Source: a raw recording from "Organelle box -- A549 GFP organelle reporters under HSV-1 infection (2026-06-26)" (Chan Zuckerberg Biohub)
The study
Live A549 human lung adenocarcinoma cells, each well carrying one GFP-tagged organelle marker, are left uninfected or infected with mCherry-tagged herpes simplex virus 1 (HSV-1) at MOI 3 and imaged by spinning-disk confocal every 3 h.

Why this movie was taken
It is one of 32 infected fields (wells B5, C5) filmed with the G3BP1 marker; 9 uninfected fields come from well A5. The field was not chosen for what it shows. Four panels of one field: top left, GFP-tagged G3BP1, a stress-granule marker (maximum projection, which may not span the full cell depth); top right, label-free phase reconstructed from brightfield; bottom left, viral mCherry, which fills infected cells; bottom right, Hoechst (DNA). The last three are single planes. Seven frames, at 0, 3, 6, 9, 12, 15 and 18 h after virus was added; 0.352 µm per pixel. Fluorescence is reduced in size and shown at gamma 0.7 with fixed contrast; the brightest parts can saturate. Bleaching, drift and focus are uncorrected. Cells can move, divide or detach unseen between frames. Fields of one well may overlap and are not independent replicates.

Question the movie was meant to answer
Do the G3BP1 signal, cell shape, DNA stain and viral mCherry change over 18 h after HSV-1 is added, and if so when and in which cells?

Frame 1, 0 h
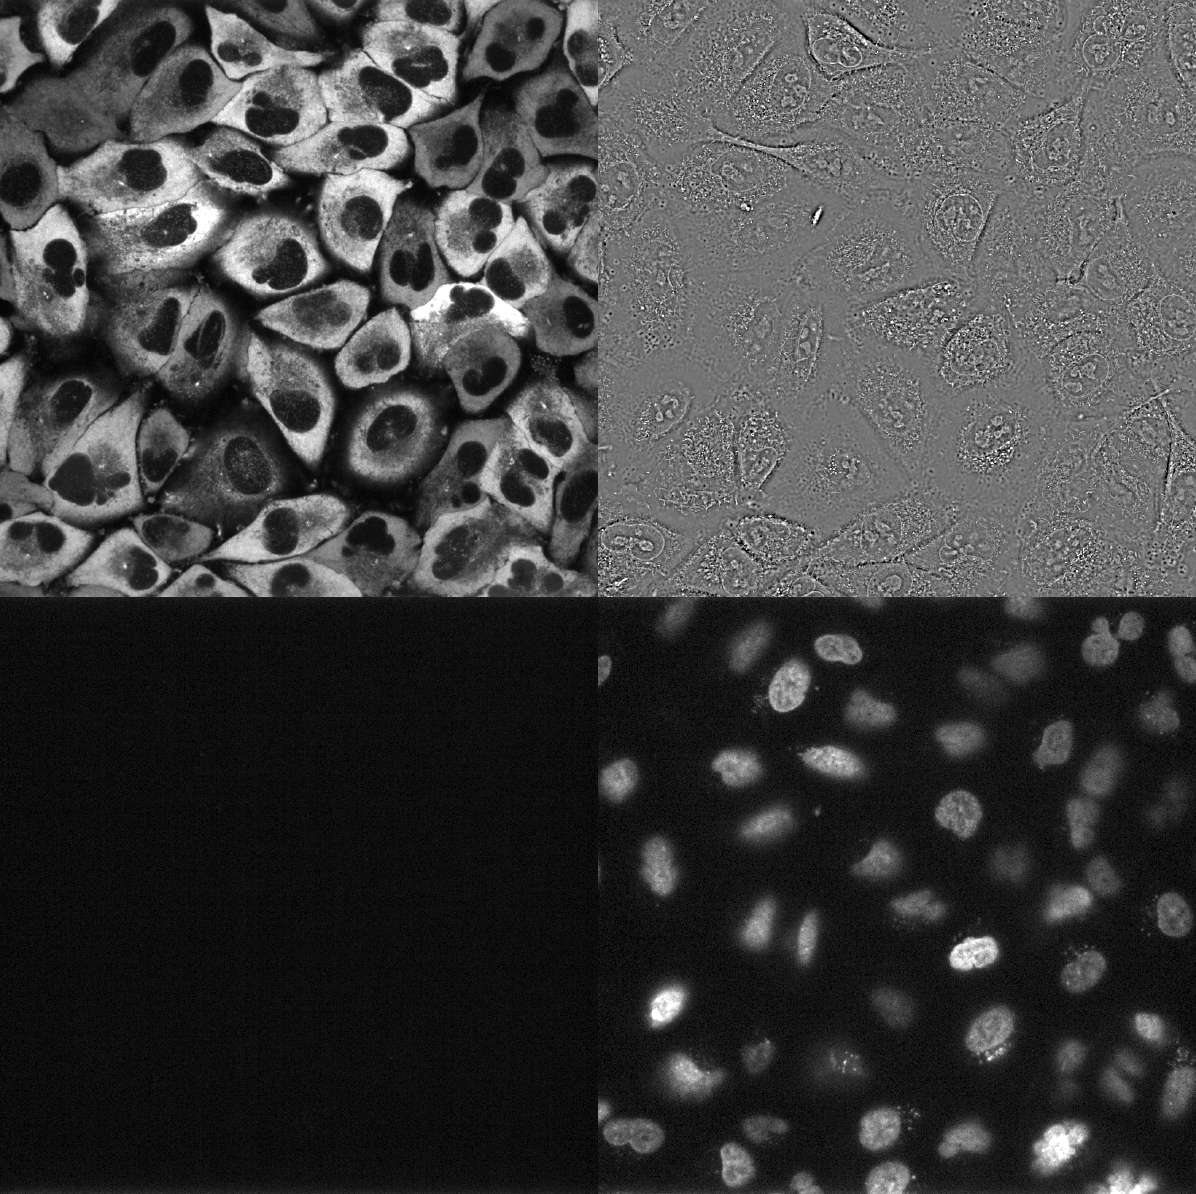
These A549 lung epithelial cells are unstressed by the G3BP1 measure and show no sign of viral gene expression yet. G3BP1 is an RNA-binding protein that normally stays dissolved in the cytoplasm. When translation initiation stalls, for instance after PKR senses double-stranded RNA and phosphorylates eIF2α, mRNAs leave the polysomes and G3BP1 condenses with them into stress granules. HSV-1 should test this switch: in other work its transcripts can activate PKR, while ICP34.5, Us11 and the vhs nuclease oppose the response, so granules may or may not form.

Here G3BP1 is spread through the cytoplasm and largely excluded from nuclei. A few cells carry one or two small bright dots near the nucleus, too sparse to indicate a general stress response. Expression of the tagged protein differs several-fold between neighbours, so later comparisons are best made within a cell. The cells are flat and form a nearly confluent layer, with nucleoli visible in phase. Hoechst shows interphase nuclei, many lobed or accompanied by smaller nuclear bodies, so this irregularity precedes any visible infection. The faint Hoechst specks beside some nuclei are unexplained. Viral mCherry is absent, as expected before incoming genomes reach nuclei and are expressed; which cells have taken up virus cannot be told.

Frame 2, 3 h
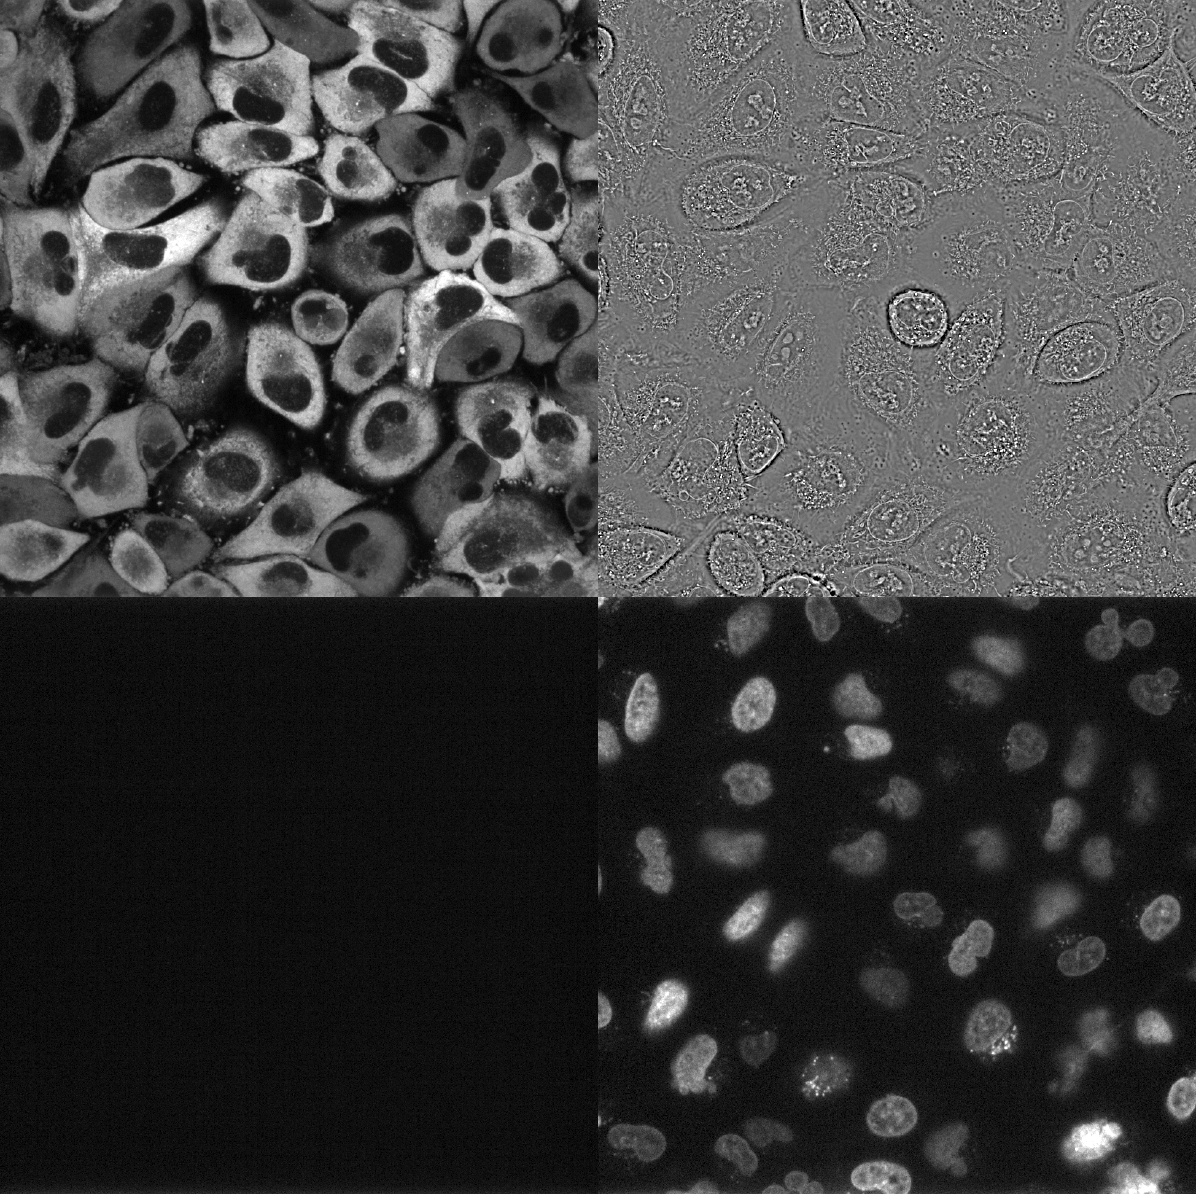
Some cells are pulling in their edges before any viral mCherry is detectable, and they still have not assembled stress granules. Several cells have become compact and refractile in phase, but the layer as a whole covers about the same area as at 0 h, so retraction is still local. Small G3BP1-containing fragments lie in the gaps, probably membrane and cytoplasm left behind by retracting edges. One formerly tapered cell near the centre has rounded up, yet its nucleus remains lobed and its DNA uncondensed, which argues against metaphase. Early viral disturbance of adhesion or actin is the likelier cause: two uninfected fields filmed on the same schedule show no such change at 3 h and are slowly gaining cover, while an infected field from the other well also starts to contract. Wells differ in starting density, so this is support rather than proof.

G3BP1 remains dispersed in the cytoplasm, with only isolated dots like those at the start, so there is no sign of a widespread translation arrest. Viral genomes may already be in nuclei, with too little tagged product made to see. Nuclei otherwise look interphase; the Hoechst specks persist and are more conspicuous in two cells, possibly just from focus.

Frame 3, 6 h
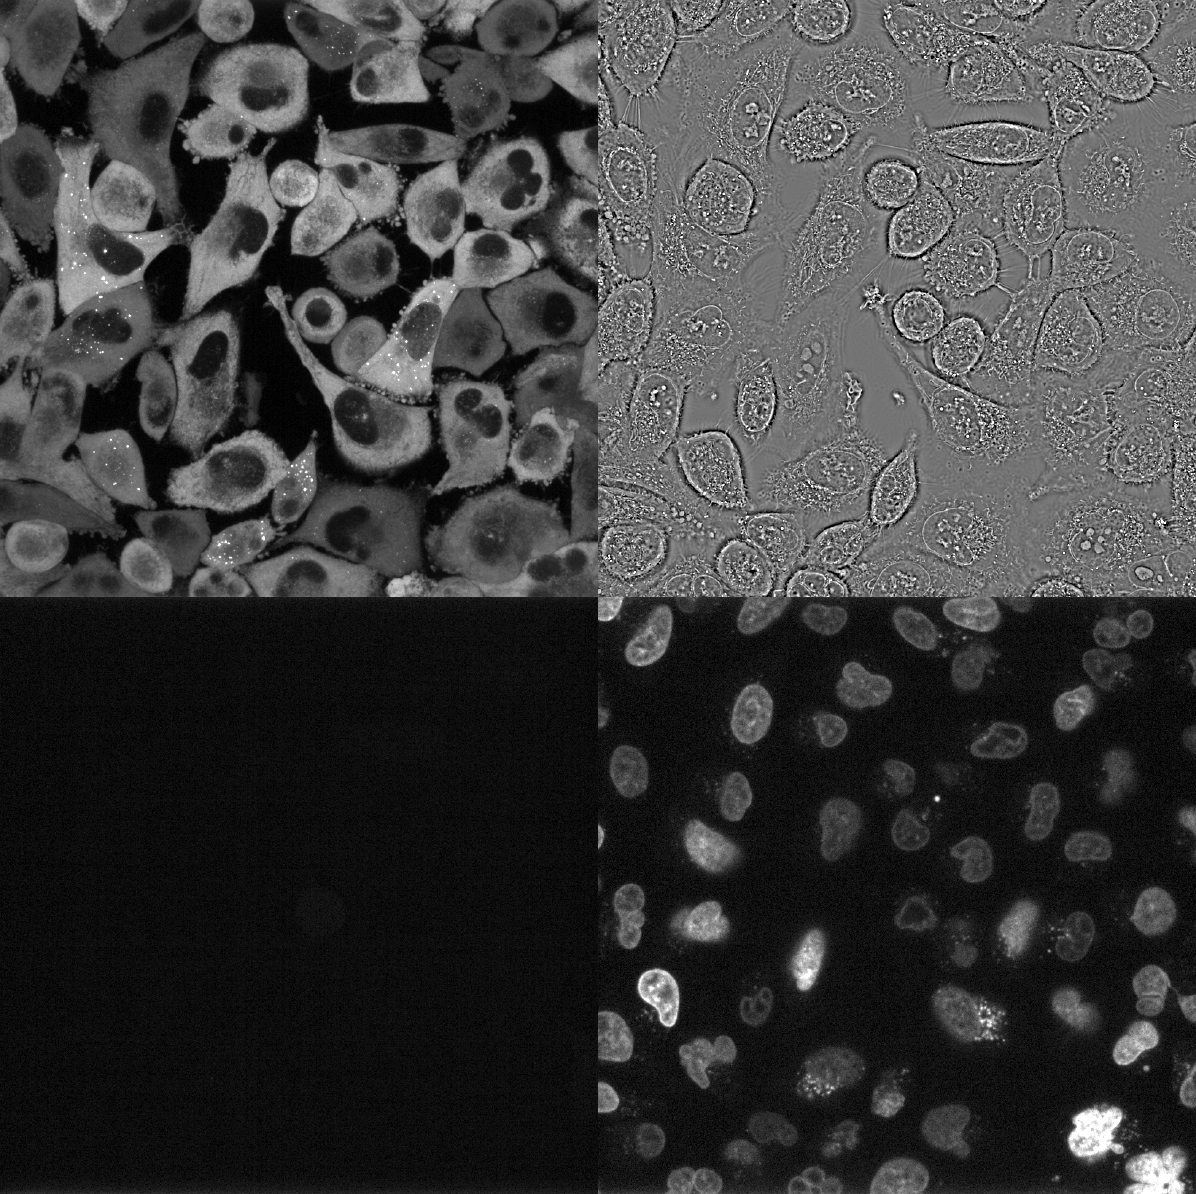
Some cells have now switched to condensing G3BP1. About half a dozen carry many small, round cytoplasmic foci, including two large neighbours and several small, tapered cells, where G3BP1 was dispersed at 3 h, while most cells remain diffuse. Uninfected fields show no such foci at this time, so the response goes with infection. It could be PKR-driven stress granules, but small size fits another body at least as well: in other work, double-stranded RNA makes wild-type A549 cells form small G3BP1 bodies as RNase L degrades mRNA, with canonical granules appearing when RNase L is removed (PMC7008361). The marker cannot separate these. None of the granule-bearing cells shows clear viral mCherry, so they could be infected with little reporter, or uninfected and stressed.

Viral expression is just detectable in at least three cells: most clearly the one that had rounded by 3 h, and more faintly a spindle-shaped cell above it and one at the right edge. The rounded cell and the spindle lack granules, and their DNA forms a rim around a dim interior, as when viral replication compartments push chromatin outward. That makes early infection a likelier cause of the rounding. Several mCherry-negative nuclei also look rim-stained, though sharper focus may contribute. Elsewhere, cells continue to retract, leaving wider gaps, thin fibres and beaded edges.

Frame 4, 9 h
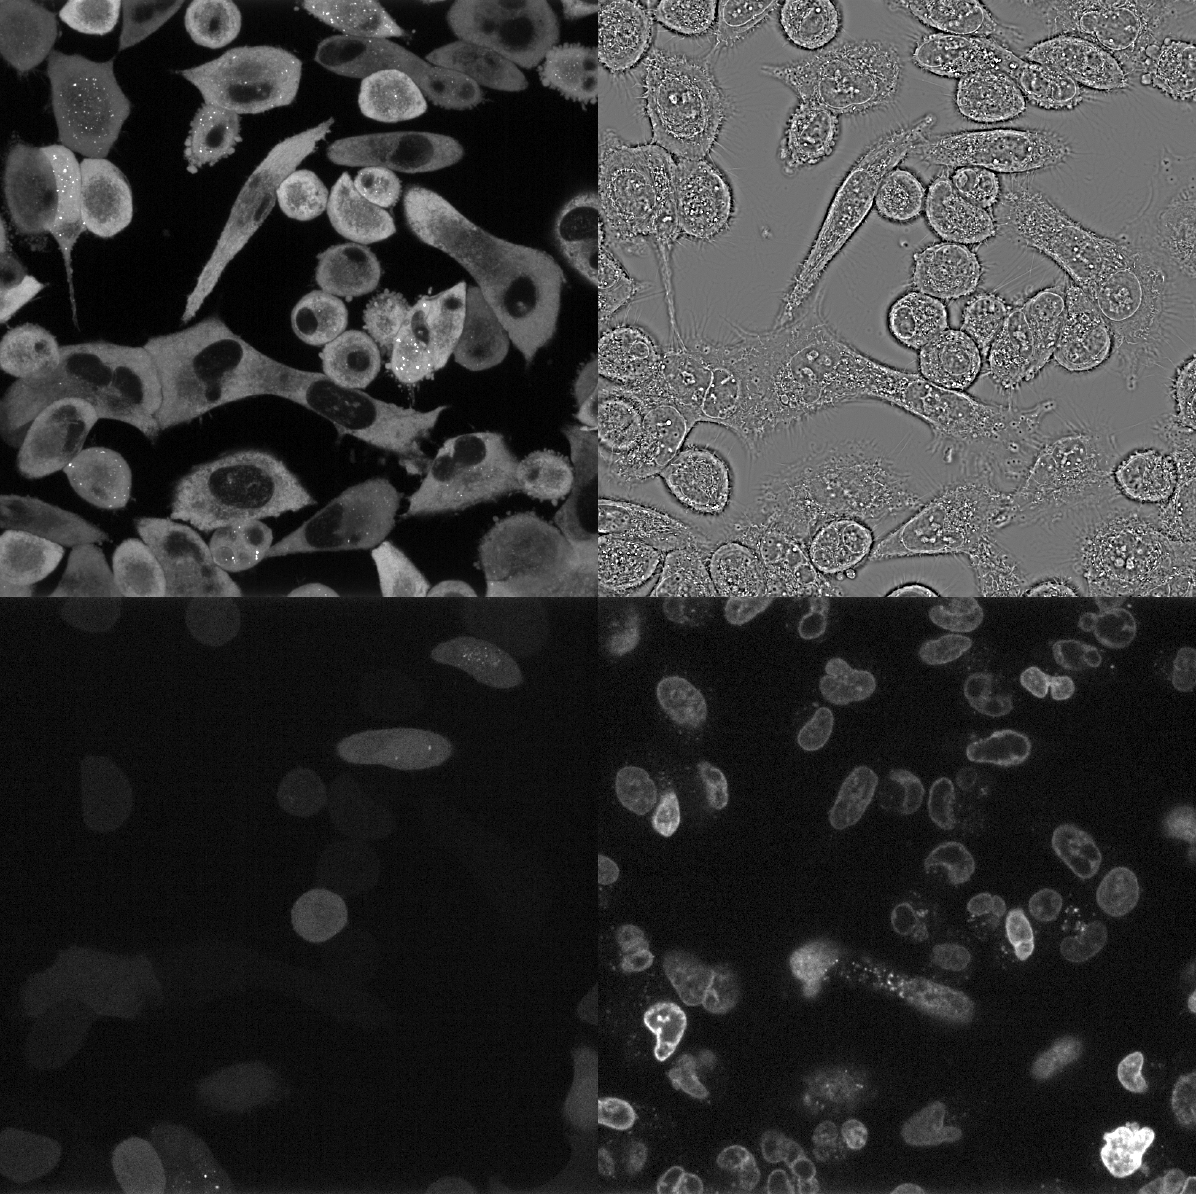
Viral gene expression is now spreading through the field: well over a dozen cells contain mCherry, covering about a quarter of the cell area, against about three faint cells at 6 h. The earliest rounded cell has brightened and the spindle-shaped cell, fainter than it at 6 h, has overtaken it, so cells enter this phase asynchronously.

The clearly mCherry-positive cells keep G3BP1 mostly dispersed, while the most granule-rich cells, including a contracted pair near the centre and a tailed cell beside a positive one, have no clear mCherry. Viral antagonists probably hold off granules where expression succeeds; equally, translation arrest or mRNA decay could block the reporter in granule-bearing cells. At MOI 3, about 95% of cells should receive virus if the titre holds here, so these cells may be restricted or delayed rather than uninfected.

Retraction has accelerated: the area covered by cells falls from about four fifths to under three fifths, leaving wide gaps and many rounded cells. It includes mCherry-negative cells, so it does not require detectable reporter. Nuclei with DNA rims have risen to about a fifth and are essentially absent from uninfected fields; they occur in positive cells, consistent with chromatin displaced by replication compartments, but also in negative ones.

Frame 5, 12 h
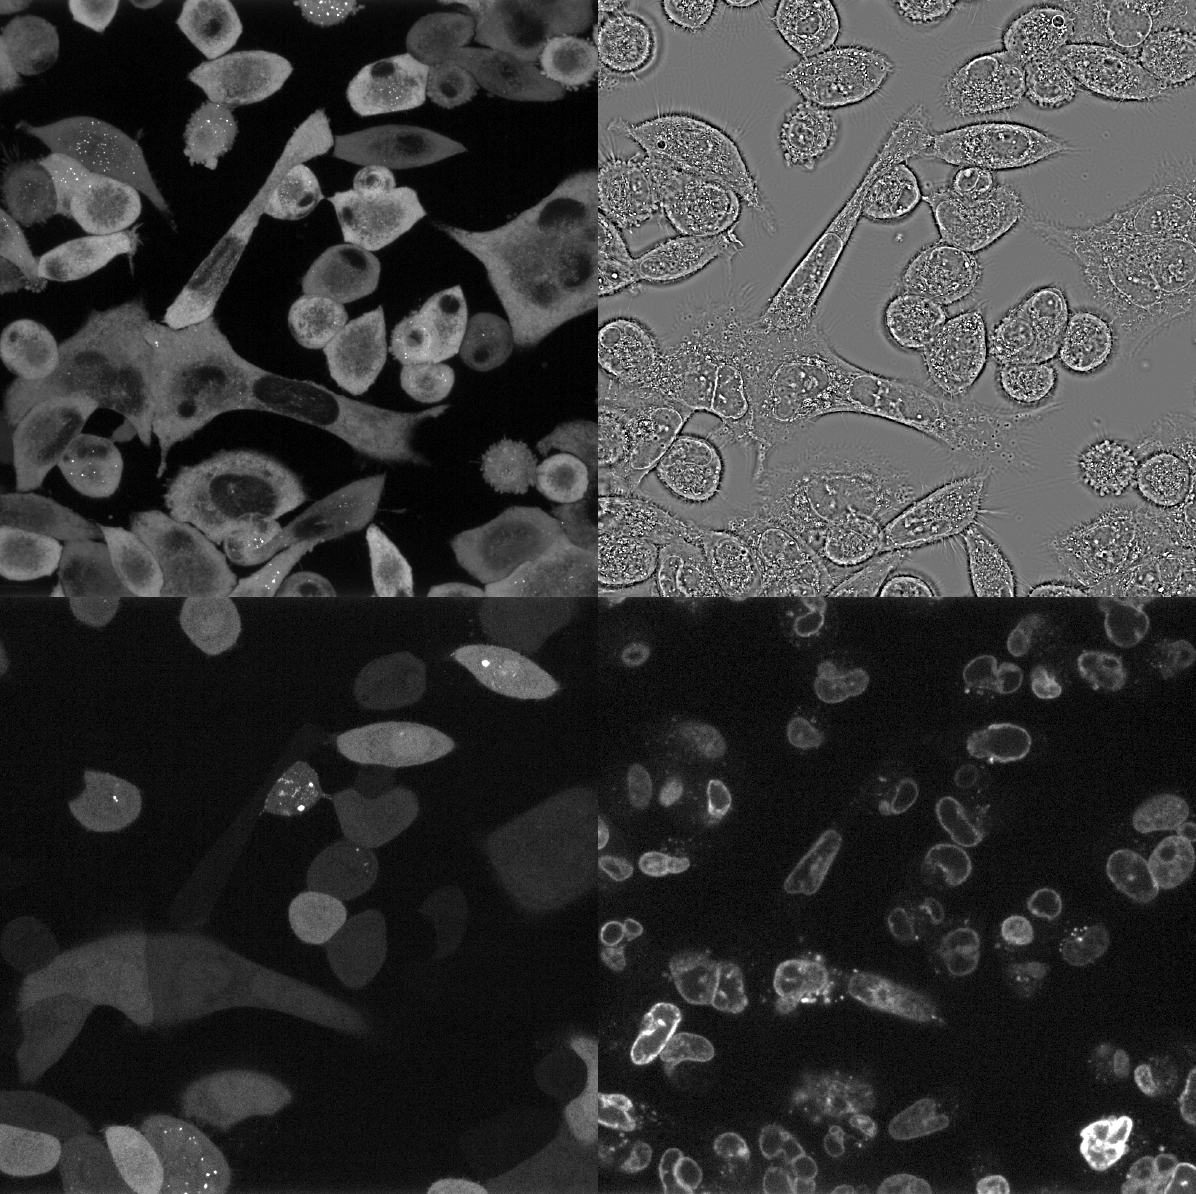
Viral gene expression is now reaching most cells, including the broad, flat ones. The adjoining flat cells left of centre were faint at 9 h, the left ahead of the right, and now fill with mCherry. Its level steps at their border, so these two have not fused. At the right edge the opposite may have happened: at 9 h an elongated cell and an edge cell lay apart across a gap, and now one broad body with at least three nuclei occupies their place, with evenly spread mCherry and no visible border. Cell-cell fusion would explain this, but overlap or an unseen neighbour beyond the field could mimic a syncytium. Several cells also concentrate mCherry into bright spots, perhaps lysosomes or aggregates.

The split with granules largely holds. Strongly positive cells keep G3BP1 mostly diffuse, while several granule-bearing cells remain clearly negative, even touching positive ones. Foci have thinned in the contracted central pair, so condensation may be partly reversible. Faint mCherry has appeared there, in the member with fewer foci.

Rounding is not one-way: some compact cells, including positive ones, have become tapered or angular again. The bright spindle's DNA remains a rim around a dim nucleus where mCherry is enriched, consistent with replication compartments.

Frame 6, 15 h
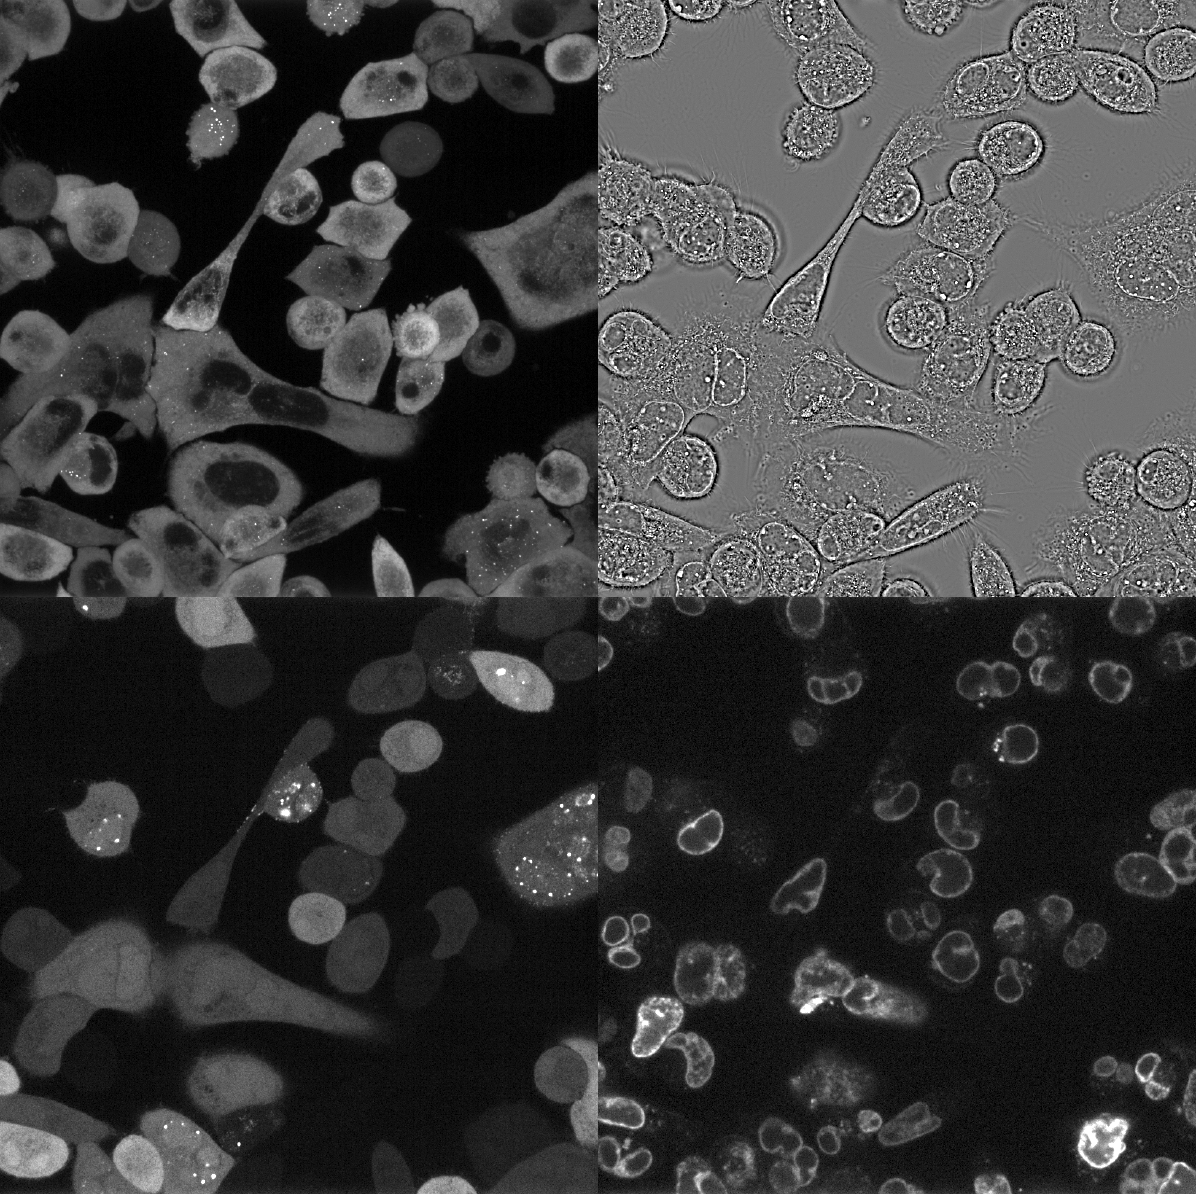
Viral expression is maturing in cells already positive and still spreading to late ones. The long dumbbell-shaped cell, barely positive at 12 h, now fills with mCherry. The broad cell at the right edge has gone from even mCherry to dozens of bright spots, possibly lysosomes or aggregates of tagged product. The two flat cells now have similar mCherry but a dark line between them, so they still look unfused.

Nuclear remodelling has advanced: about half of nuclei now show DNA rims around dim interiors, against none or almost none in uninfected fields. The bright spindle has rounded, and its nucleus is now almost a ring, consistent with expanded replication compartments.

The granule split is weakening from both sides. A broad lower-right cell that became faintly mCherry-positive at 12 h has now acquired many G3BP1 foci, so weak expression does not prevent condensation. A small granule-bearing cell tucked under the broad flat cell, mCherry-negative at 9 h, is now clearly positive and still holds foci, so condensation delays expression at most. The large granule-rich cell at upper left has apparently rounded and lost most foci without clear mCherry, so granules can disperse without detectable reporter. In the contracted central pair, the mCherry-negative member has become compact and blebbed, possibly dying.

